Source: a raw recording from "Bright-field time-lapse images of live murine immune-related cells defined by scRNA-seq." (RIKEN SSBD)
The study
Single live mouse cells were filmed in bright field, then isolated by an automated cell picker and profiled by single-cell RNA sequencing, which gave each cell its type. One set covers three cell lines (T cell, leukemia, hematopoietic progenitor), the other primary blood CD4+ T, CD8+ T and B cells.

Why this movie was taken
It is one of many recordings pairing a live cell's appearance over time with its sequencing-defined type; it was not chosen for any event. This cell was assigned to the T cell line; the three lines were probably imaged as a mixture (inferred from the file name). Greyscale transmitted light, Nikon Ti2-E inverted microscope, 20x objective, one focal plane. There is no fluorescent marker; brightness is optical contrast and depends on focus. 30 frames, 1 min apart, 0 to 29 min. The field is 32 x 32 µm, enlarged 4x to 400 x 400 pixels (0.08 µm per pixel; original 0.32 µm), with one fixed contrast and no frames dropped or averaged. The crop appears re-centred on the cell in each frame, so travel cannot be read. No treatment or control is recorded; medium, temperature and substrate are unknown.

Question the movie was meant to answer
What do the outline, shape and internal bright-field texture of this cell look like over 29 min, and do they change?

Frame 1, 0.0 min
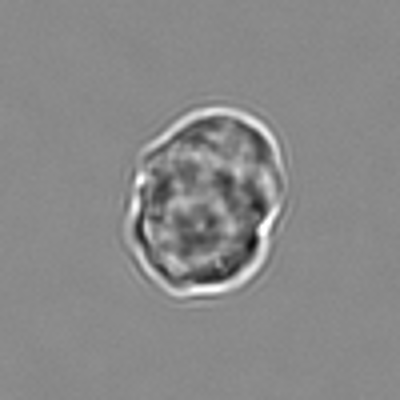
This is a single living cell from a mouse T cell line: a lymphoid cell that grows in suspension, with a large nucleus, a thin shell of cytoplasm holding mitochondria and vesicles, and an actomyosin cortex under the membrane. In lymphocytes generally, cortical tension pulls the cell toward a sphere, while local actin assembly or pressure-driven blebbing pushes the surface out, so the outline reports the balance between the two within minutes. The recording asks how far outline and internal texture hold or shift over 29 min in a cell whose type is known from its transcriptome; nothing was added to provoke it.

At the start the cell is intact and not at rest as a smooth sphere. It measures roughly 12 by 15 µm, larger than a resting primary lymphocyte and in keeping with a growing line. A broad lobe bulges at one end, set off from the rest by a sharp notch on one flank and a shallower angle on the other, which suggests uneven cortical tension, perhaps a protrusion or early polarity. A cleavage furrow is a weaker alternative, since the notches are shallow and unequal. The interior is mottled; a rounded, paler-rimmed region in the larger part may be nucleus, but without a marker its boundary is uncertain.

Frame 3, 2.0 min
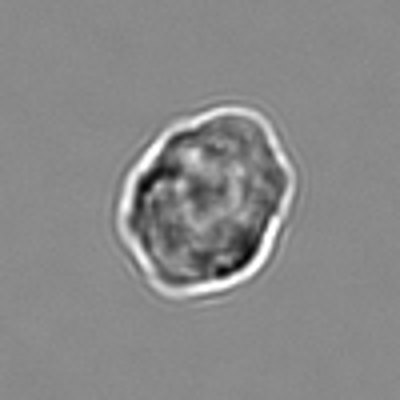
The cell is remodelling its surface within a minute or two, without lasting constriction. The angle on one flank has already filled out by 1 min, while the sharp notch opposite persists, then opens almost flat by 2 min. The lobe merges into a faceted outline with several blunt corners and a new shallow dent beside its tip. Length holds near 15 µm while the width grows by about 1 µm, so the projected outline enlarges by roughly a tenth. Cytoplasm is probably being redistributed into the refilled flank under a cortex whose tension keeps shifting from place to place, as actomyosin contracts in one patch and relaxes in another; slight flattening or tilting of the cell could add to the larger profile. This further weakens the cleavage-furrow reading, since a furrow should deepen.

The interior reorganises too: a dark patch appears under the refilled flank and becomes an arc, perhaps cytoplasm or organelles moving into that region. Rolling of a loosely attached cell, or a focus shift, could also contribute. The rounded region I tentatively called nucleus is no longer recognisable in the same place, so that identification is now weaker.

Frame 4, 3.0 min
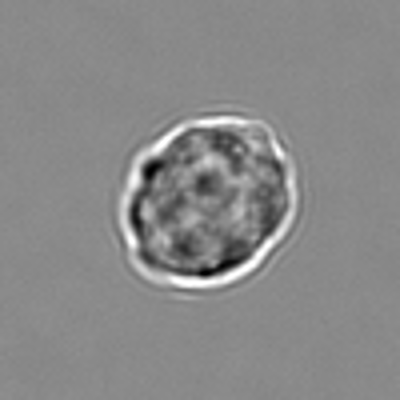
The cell turns in the plane by about 20° while pushing out a small new bulge. The long axis of the outline and the internal pattern swing together by the same amount, so the whole cell has probably rolled or pivoted on a loose attachment. The outline compacts only slightly, from about 15.6 to 15.1 µm long with the width near 12.6 µm, and cortical contraction need explain no more than that small shortening of the broad end.

At one shoulder of that end, a pale corner roughly 2–3 µm across now sits outside a darker, granular arc, behind a thinner, fainter rim. Organelle-poor cytoplasm has probably filled it, as in a bleb, where pressure lifts membrane off the cortex; a small actin-driven protrusion would also exclude organelles, and one frame cannot separate the two. The opposite flank is finely scalloped, so tension remains uneven.

Inside, the dark arc under the flank has broken into separate patches. A dark central spot, vague before, is now more distinct; it could be a nucleolus, but a focus change could sharpen any dense structure.

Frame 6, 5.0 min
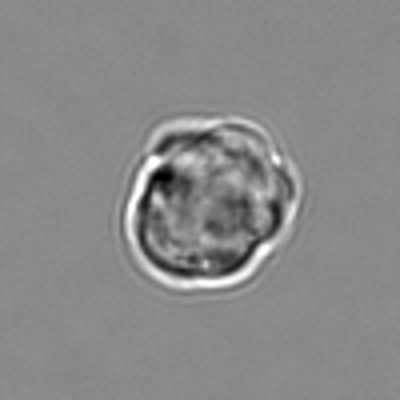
The cell has moved from one small bulge to several rounded lobes, and the pattern now looks more like blebbing than a single leading edge. The pale shoulder bulge of 3 min broadens to about 5 µm by 5 min, with a smooth, thin rim outside a darker inner boundary, as expected if cytoplasm poor in organelles fills membrane lifted from the cortex. A neighbouring lobe overlaps it, probably at a different height, and a smaller one projects from the adjacent flank. At the opposite end, a lobe marked off by a notch at 4 min is gone by 5 min, leaving a smooth curve, probably by retraction or by rolling out of view.

The cell stays near 14 µm across, so it is reshaping without obvious swelling or shrinkage. Apoptotic blebbing is possible, but no fragments or collapse support it. The central spot persists at 4 min but is lost by 5 min, weakening the nucleolus reading.

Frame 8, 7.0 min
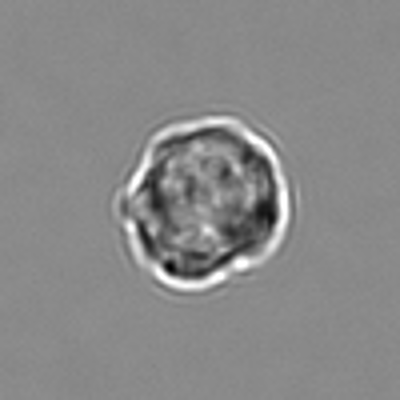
The cell keeps turning its surface lobes over within a minute or two, much as in other blebbing cells, where actin and myosin reassemble under lifted membrane and pull it back. The overlapping lobes at one end merge into a smoother outline by 6 min and a shallow, faceted cap by 7 min. Meanwhile a pale lobe about 5 µm long spreads along the adjacent flank at 6 min, outside a dark inner boundary. By 7 min that flank has a firm rim with dark, granular material close beneath it, so cytoplasm and organelles have probably re-entered the region, although rolling could do the same.

A notch still borders this flank, and a small bulge about 1 µm high has appeared on the opposite side. The cell remains about 13–14 µm across without fragmenting, which continues to favour reversible blebbing over death.

A rounded, mottled interior with several dark spots is now clearer and may be nucleus, but a changed orientation or focus could produce it.

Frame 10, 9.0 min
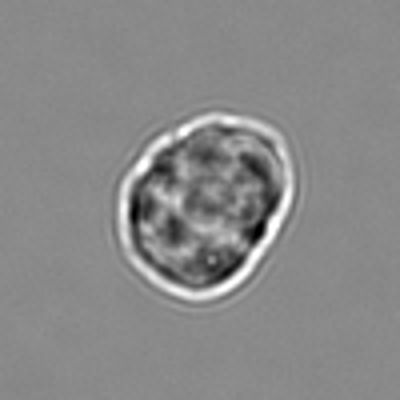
The cell rounds off its lobed margin and stretches into a smoother oval, about 15 by 12 µm, as its projected outline grows by roughly a tenth from 7 to 9 min. The small side bulge is gone by 8 min, when shallow notches still flank one end. By 9 min that end is a smooth cap, so cortical tension there has probably evened out. The long sides are flatter, with one dented, which fits contraction along the flanks or early polarisation. Since the profile enlarges as well as lengthens, the cell has probably also relaxed or flattened, or rolled to present a longer side; a single focal plane cannot tell these from a change in volume.

Blebbing has probably not stopped: at the opposite shoulder, a pale crescent 1–2 µm deep lies between a thin rim and a dark inner arc by 9 min, like earlier organelle-poor lobes.

Near the smooth end, a small ringed dot, perhaps a vesicle or lipid droplet, changes from dark- to bright-centred and lies about 2 µm away. If it is the same body, it has probably shifted height relative to focus. The internal spots regroup too, so the nucleus I suggested at 7 min remains unconfirmed.

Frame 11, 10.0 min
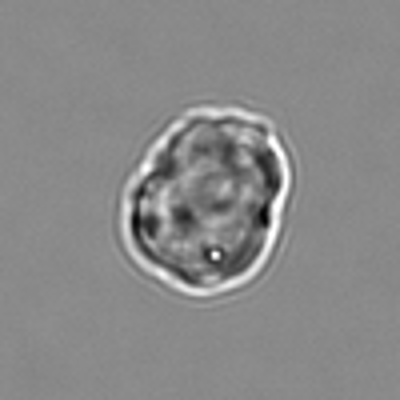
The cell is refilling its latest bulge while its cortex goes on pulling in elsewhere. The pale crescent at the shoulder is gone, and dark, granular material now lies almost against the rim, which has hardly moved at its widest point. Cytoplasm and organelles have therefore probably flowed into the lobe, perhaps as the cortex rebuilt beneath the membrane.

The smooth oval of 9 min was brief. The neighbouring end is now gently scalloped, with a small projecting corner, and shallow dents on the two flanks give a slight waist. They could be local contractions of the kind seen before; facing dents might also suggest a furrow, but these are shallow and unequal, and would have to persist and deepen.

The ringed dot near the opposite end stays within about 0.5 µm but brightens sharply, as a refractile vesicle or lipid droplet would on a small change in height or focus. Its steady position argues against much rolling this minute, so the refilling is more likely real. The nucleus remains undefined.

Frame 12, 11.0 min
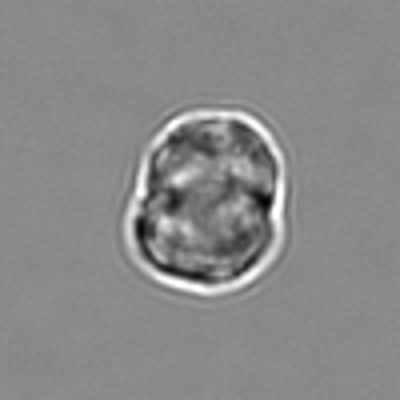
The cell smooths the end that was scalloped a minute ago into an even dome, while a slight waist persists between the dome and the broader opposite end. The small projecting corner is gone and the recently refilled shoulder has drawn in by roughly half a micrometre. The cortex has probably contracted there, completing the bulge's retraction.

The two flank dents now face each other more squarely, with dark material still wedged beside one of them. That keeps a contractile band, or even an early furrow, possible. However, the waist remains about 11 µm across, and one dent lies about 2 µm from its earlier position. A furrow should narrow, and no paired nuclei are evident, so shifting cortical contraction remains the better reading.

The refractile dot has vanished and the internal patches have rearranged. The vesicle or droplet has probably left focus, through organelle movement or cell rotation, so some of the change in outline may also come from rolling.

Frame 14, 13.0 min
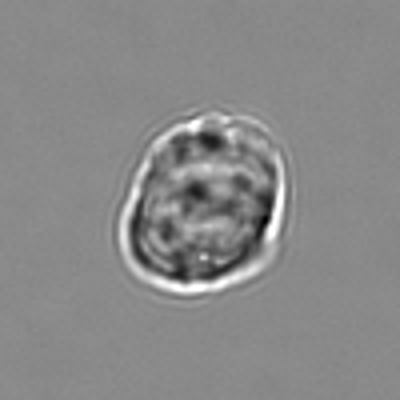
The cell gives up its waist and puts its activity back into blebbing at the dome. By 12 min one flank dent has sharpened into a step, but the dent opposite has straightened; by 13 min the step has relaxed to a gentle slope and the middle of the cell is wider than the 11 µm waist. A cleavage furrow would have tightened from both sides, so this was probably transient, uneven cortical contraction.

Meanwhile one shoulder of the dome pales at 12 min, and by 13 min a lobe 3–4 µm long lies there under a thin, faint rim, beside a smaller bump with a dark patch below it. Pressure has probably lifted membrane from weakened cortex again, though actin-driven protrusion is not excluded.

The refractile dot, presumably the same vesicle or droplet, is back near the broad end and stays within about 0.5 µm from 12 to 13 min, which argues against much rolling as the lobe grew. Bright arcs now bracket a central region with dark spots, possibly nucleus, but still unconfirmed.

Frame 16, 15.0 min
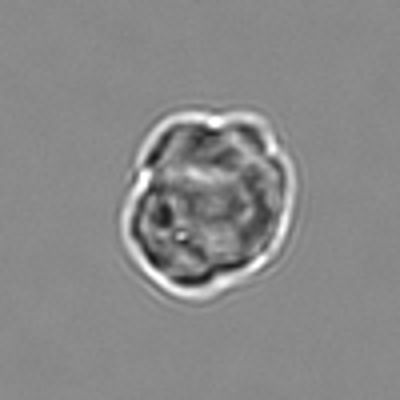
The cell spreads its blebbing to the other shoulder of the dome, then firms up both sides within a minute. At 14 min a new lobe about 3–4 µm long, mottled inside, sits above a sharp notch on one flank, while the older pale lobe still lies outside a dark inner arc. By 15 min neither pale, thin-rimmed lobe remains: that end carries rounded bulges with firm rims and dark material close beneath, separated by bright notches. Cytoplasm has probably refilled them as cortex reassembled, with the notches marking where the surface is still held in. A focus change could also sharpen the rim.

The flank notch persists from 14 to 15 min, and another now lies roughly opposite, about 10 µm away. A furrow is therefore worth watching, but the other indentations argue for patchy contraction.

The refractile dot moves about 1 µm, then 2 µm inward, so organelle movement or some rolling accompanies the reshaping. The central region bracketed at 13 min has not held its pattern, so the nucleus remains unidentified.

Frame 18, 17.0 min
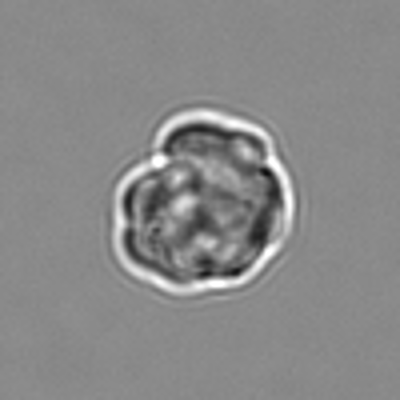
The cell keeps its paired notches and tightens them, setting off a broad cap at the dome end. At 16 min the outline has smoothed elsewhere to nearly oval, but the flank notch is still about 0.4 µm deep, as it was at 15 min, and a small dent remains roughly opposite, beneath a pale, thin-rimmed lobe about 3.5 µm long that is probably a fresh bleb. By 17 min the flank notch has doubled in depth to about 0.9 µm, and the pale shoulder has a firm rim and belongs to a cap about 9 µm wide and 4 µm high.

The cortex has probably contracted around the cap's base while pressure pushed the adjoining flank out into two rounded lobes. The neck has narrowed from about 10.5 µm at 15 min to about 9 µm, with both indentations persisting, so a furrow is a more serious possibility than before. Against it, the tightening is strongly one-sided, no separated nuclei are visible, and the band would cut off only a small cap. Transient constriction still fits better.

The refractile dot stays within about 0.5 µm until 16 min, then is lost as the interior rearranges, so rolling may contribute to the later change.

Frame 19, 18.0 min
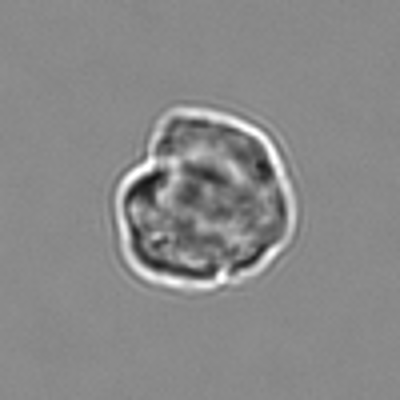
The cell releases one side of the constriction around its cap, so the band seen a minute ago was not a closing furrow. The shallower notch has filled out into a nearly straight flank, while the deep one opposite stays in place but opens into a broader angle. Cytoplasm has probably pushed back through the neck as cortical tension there fell; the cell is still about 14 µm across.

Tension has also shifted elsewhere. The two lobes on the flank beside the remaining notch have merged into one smooth curve, with dark material gathered beneath its upper part. A small, sharp new indentation pinches the end opposite the cap. The cap's corner next to the old notch now has a thinner, fainter rim, perhaps from renewed bleb expansion, though a height change could also do this.

A small granular cluster near the lower flank, if the same one, moved only about 1 µm, which argues against large rolling. The nucleus is still not distinguishable.

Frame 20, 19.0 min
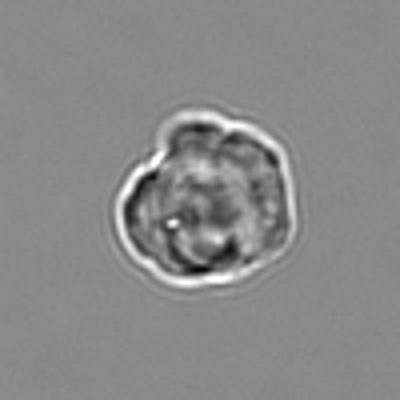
The cell breaks up its broad cap by drawing in a new point on its surface, leaving a smaller rounded lobe about 5 µm wide. One side of the lobe is the flank notch, which has been present in every frame since 14 min and is still about 0.7 µm deep; the other is a fresh notch in what was the cap's smooth outer edge. The cortex has probably contracted locally there. The lobe's firm rim and dark underlying band suggest that cytoplasm already fills it.

The sharp pinch at the opposite end has almost flattened. Beside it, the margin now has a thin, faint rim with less dark material beneath, probably a new bleb, although that edge may have changed height. The cell is still about 14 µm across, so shape is turning over without evident swelling or shrinkage.

A refractile dot reappears about 2 µm from the former granular cluster, perhaps the earlier vesicle or droplet returning to focus. A new dark arc, about 5 µm wide, nearby could be displaced organelles or an overlapping lobe; some rolling remains possible.

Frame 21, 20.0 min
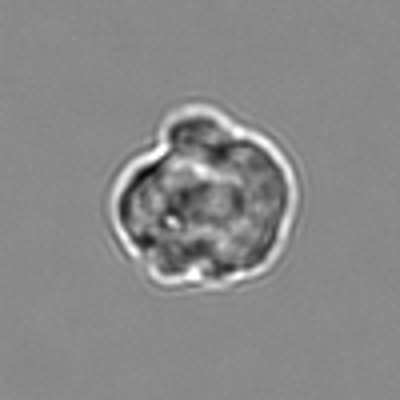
The cell rounds its body while keeping the lobe at the former dome end pinched off, and it sets up new constrictions at the opposite end. The lobe is now about 6 µm wide and stands out further, with mottled cytoplasm inside and dark material wedged at one side of its base. The flank notch, about 0.7 µm deep, has now lasted at least six minutes, so the cortex is probably holding a contracted collar there while pressure pushes the lobe outward. The collar would cut off only a small piece, which does not suit division.

The margin that was thin and faint a minute ago now has a firm rim with a dark band beneath, as expected if that presumed bleb refilled and rebuilt its cortex. Nearby, a sharp pinch and a break in the rim bound a new lobe about 4 µm wide.

The refractile dot stays put within the cell, arguing against much rolling. The dark arc has broken into patches, so it was not a lasting structure.

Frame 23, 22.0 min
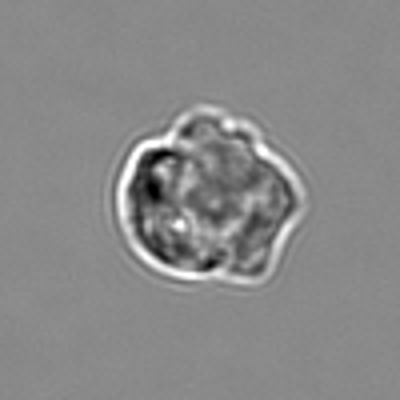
The cell pulls in its long-standing lobe and then replaces it, while moving its constrictions to new sites. By 21 min the rounded lobe has flattened into a low peak, with a broken, faint rim and dark material drawn toward its base, probably as cortical contraction squeezed cytoplasm back into the body. By 22 min two smaller lobes, about 4 and 3 µm wide, stand there with thin rims and a bright cleft between them. The old notch still marks one side, so this region probably keeps re-blebbing at a weak cortex.

At the opposite end, the pinched lobe has given way to a smooth curve with a firm rim and dark underlying band, consistent with refilling. Beside it the rim breaks up at 21 min, and a new lobe about 4 µm wide projects by 22 min. A corner that appeared on the adjoining flank at 21 min persists, and the margin between it and the lobe bends inward, suggesting local contraction.

The refractile dot shifts only about 1 µm, against large rolling. The cell shows no evident swelling, shrinkage or fragmentation.

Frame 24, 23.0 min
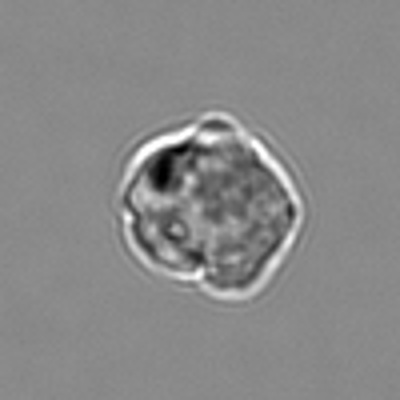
The cell draws in most of its double lobe, smooths that end, and pushes the lobe at the opposite end further out. Only a cap about 3 µm wide and 1 µm high remains, with a bright band across its base. The shoulders beside it now slope evenly, so cortical contraction has probably squeezed cytoplasm back into the body.

The opposite lobe is now about 5 µm wide with a rounded, firm rim, and the inward-bent margin beside it has filled out nearly straight. Pressure has probably refilled this region, while the notch on the lobe's other side sharpens, with dark material wedged next to it, as if cortex still holds the surface in there.

A small new notch indents another flank. Just above it the rim is thin and the dark underlying band has given way to paler cytoplasm, perhaps an early bleb. The refractile dot turns dimmer and dark-ringed but moves only about 0.5 µm, consistent with a small height change and against large rolling.

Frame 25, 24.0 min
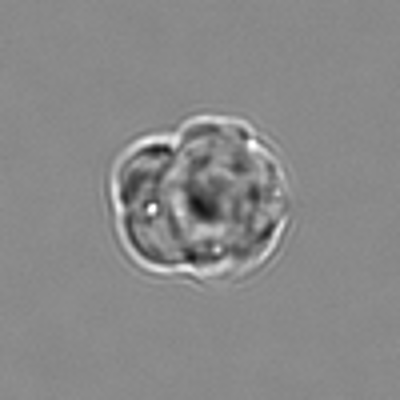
The cell reblebs around the former dome end while drawing in its opposite lobe. The 3 µm cap has given way to a rounded lobe about 6 µm wide, mottled inside and bounded by a notch on each side. On the adjoining flank, the firm rim has become thin and broken outside granular material, which suggests another patch of lifted membrane; however, the rim is dimmer around most of the cell, so a change in height probably accounts for part of this. The opposite lobe has flattened and its notch has nearly opened out, so cortical contraction has probably squeezed its cytoplasm back. The cell shortens along that axis from about 14.5 to 12.5 µm, and its projected outline shrinks by a tenth, as it would if the cell also rounded up or rolled.

A curved line now runs inward from one notch, probably a surface fold or overlapping lobe. It might edge a nucleus, but its continuity with the notch favours a fold. With little indentation opposite, it is weak evidence for a furrow.

The refractile dot brightens and moves about 1.5 µm within the cell, and the large dark patch beneath the flank disperses as a dark spot about 2 µm across appears centrally. Some rolling or height change therefore probably accompanies the reshaping.

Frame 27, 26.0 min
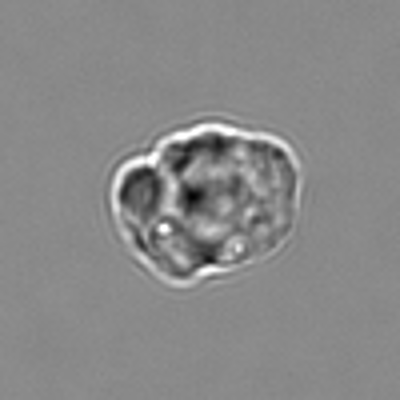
The cell reabsorbs its 6 µm dome lobe, firms up part of the thin-rimmed flank, and isolates a smaller lobe on the other flank. By 25 min the dome lobe has narrowed to a peak, while the weak flank bulges to a corner outside a separate inner line, probably membrane lifted from the cortex. By 26 min the part nearest the dome has a rounded, firmer rim over granular material, suggesting refilling and cortex repair, and the cell has lengthened to about 15 µm. Further round, the rim has almost faded, so that margin is either freshly lifted membrane or has tilted out of focus.

The new lobe, about 4 µm across and dark inside, lies beside the old notch. A pale band runs inward from that notch, supporting the fold or lobe-boundary reading of the earlier curved line over a nuclear edge. The opposite indentation is about 10 µm away, so a closing furrow remains unlikely.

The notch, the refractile dot and a second dot each shift 1–3 µm in the same rotational sense. The notch moves mainly before 25 min and the dots after, so partial rolling probably combines with cortical and cytoplasmic flow. A dark central spot stays visible alongside both dots, so it is a separate body.

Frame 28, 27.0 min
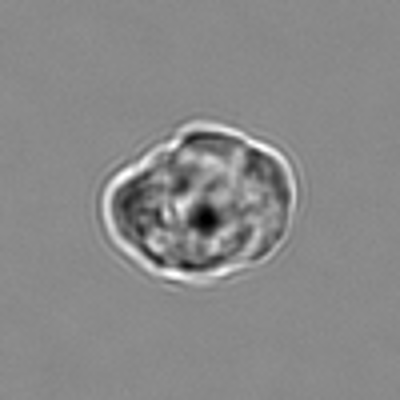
The cell takes its isolated lobe back into the body and raises a smooth, low cap on the neighbouring flank. The lobe's deep notch has opened into a gently scalloped slope, the pale band across its base is gone, and granular material now continues from the former lobe into the interior. The collar has probably relaxed and let cytoplasm flow back through. The opposite indentation has filled out too, so the paired dents were not a furrow, and the band was probably a fold or lobe boundary.

The new cap is about 5 µm wide, set off by a small step at one edge and a shallow dent at the other. The fairly even grey zone beneath its rim suggests organelle-poor cytoplasm in a new bleb. Size holds near 15 by 12 µm.

Neither refractile dot is bright now, though a dim striped granule about 1.5 µm from the first could be it out of focus. The central dark spot seen beside the dots since 24 min lies about 2 µm from its last position and looks larger and rounder. A height change or partial rolling could explain both, and may contribute to the lobe's merging. The spot cannot be called a nucleolus.

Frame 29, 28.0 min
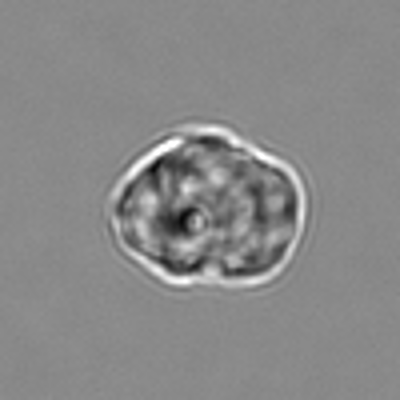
The cell smooths the scalloped flank where its isolated lobe had been and draws in the low cap, while filling out the opposite flank. The cap narrows from about 5 to 4 µm, and mottled material replaces part of the even grey zone beneath it, so cytoplasm and organelles have probably re-entered as the cortex rebuilt. The former lobe flank is now nearly straight, with a firm rim.

On the opposite side, the thin, sloping margin has rounded out over a dark band, consistent with refilling under pressure. A slight indentation and a pale gap about 2 µm wide interrupt that band, perhaps a local fold or cortical pinch. The cell remains nearly 13 µm across there, so this is not evidence of a closing furrow.

A bright-centred ring about 2 µm across, edged by a dark crescent, now lies about 1 µm from the dark spot of 27 min. It could be that same dense body at another height, or a vesicle beside it. The small refractile dots are unlikely to be the same body, since they were visible together with the dark spot at 24–26 min. Its nature, whether large vesicle, vacuole or nuclear structure, stays open.

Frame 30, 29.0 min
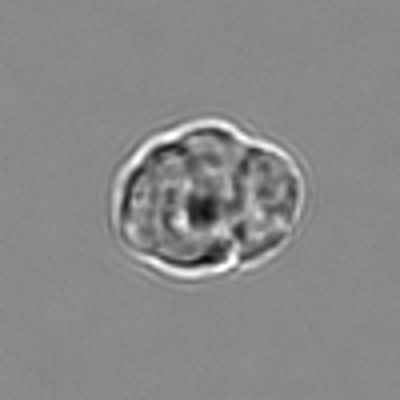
The cell tightens the slight pinch of a minute ago into a sharp cleft that partly sets off one end as a lobe about 5 µm wide. A bright fold about 2 µm long now cuts inward, with dark material wedged on both sides, so the pale gap at 28 min was probably this cortical contraction beginning. The lobe's rim has thinned, perhaps from membrane lifting or tilt. Across the cell, the low cap rounds up again between two shallow dents. One faces the cleft about 9.5–10 µm away, so a furrow cannot be excluded in the last frame, though earlier paired dents relaxed.

The ring gives way to a dark spot about 2 µm across and 1 µm away, much like the one at 24–27 min. A single dense body near the centre, changing appearance with height, would fit, but it cannot be identified.

Over 29 min, the outline and texture change minute by minute while the cell keeps roughly 12–15 µm dimensions without fragmenting. Reversible blebbing under uneven cortical tension remains the best reading, with some rolling; the nucleus was never securely identified.

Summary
This T-line cell's shape probably reflects a balance between internal pressure and an actomyosin cortex. In blebbing cells generally, membrane lifts from weak cortex and fills with cytoplasm over 10–30 s, then cortex rebuilds and pulls it back in 1–2 min (PMC4632591), so one frame per minute catches only parts of each cycle. Without actin or membrane markers, this mechanism is inferred. The cell began as a notched 12 by 15 µm body (0 min) and turned about 20° in the plane between 2 and 3 min. Pale, thin-rimmed bulges appeared from 3 min and multiplied by 5 min. The cell smoothed into an oval at 9 min, though one pale crescent remained, then formed a slight waist at 10–11 min that relaxed by 13 min. Blebbing resumed at 12–15 min. One flank notch, present from 14 min, deepened at 17 min as a 9 µm neck set off a cap. The opposite side opened by 18 min, but this notch lasted to about 26 min as lobes rose and sank beside it. Lobes and notches kept turning over at 20–28 min, and a sharp cleft appeared at 29 min. The projected outline wavered between about 131 and 153 µm² without a trend and the cell did not fragment, which favours reversible blebbing over death; some rolling contributed.

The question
The outline is lobed and notched for most of the movie and changes nearly every minute, while the main dimensions stay around 12–15 µm. The frames at 0, 9, 17, 23 and 29 min show this well, so the outline part is answered clearly. The texture is mottled, with dark patches, a recurring refractile dot and, from 24 min, a separate dark central spot. It also changes continually, but the answer there is only partial: one focal plane cannot separate organelle movement from rolling or focus change, and the dimmer rim at 24–26 min shows that height did vary. The nucleus was never securely identified. Of three other T-line recordings, two also show irregular, changing outlines and one, a larger cell, stays nearly smooth with a single shoulder bump. Lobing is therefore not peculiar to this cell, but a handful of cells cannot show how common it is. Re-centring hides any migration.

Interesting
1. Lobes repeatedly formed beside one notch, from 14 to about 26 min, far longer than a single bleb usually lasts. Between 19 and 23 min the notch crept along the outline while the refractile dot did not turn with it, so it probably moved with the cortex and not by rolling alone. It could be a contracted patch beside persistently weak cortex, perhaps early polarity. Confidence is high for the persistence, low for the cause. Live F-actin, myosin and membrane labels would test it; blebbistatin should reduce blebbing if contraction drives it. Since lowering Arp3 thins the cortex and triggers blebbing in primary T cells (PMC7028084), branched-actin levels beside the notch are worth measuring.

2. The lobes may be a response to handling, temperature or light, or part of the line's normal behaviour. Lobed outlines in other T-line cells fit either, since all were handled alike as far as the record shows, and conditions are unrecorded. Confidence is low. Filming sister cells at controlled temperature and lower light, with a viability dye and an annexin V or caspase reporter, would test this; lobe counts could also be compared with stress-gene expression in the paired sequencing.

3. The 29 min cleft faces a shallow dent about 9.5–10 µm away. It is probably another transient contraction, as earlier paired dents relaxed, including the pair that persisted and narrowed from 15 to 17 min, but a furrow cannot be excluded. Confidence is moderate. Longer filming with a DNA dye would show whether chromosomes had separated and whether the cleft closes.

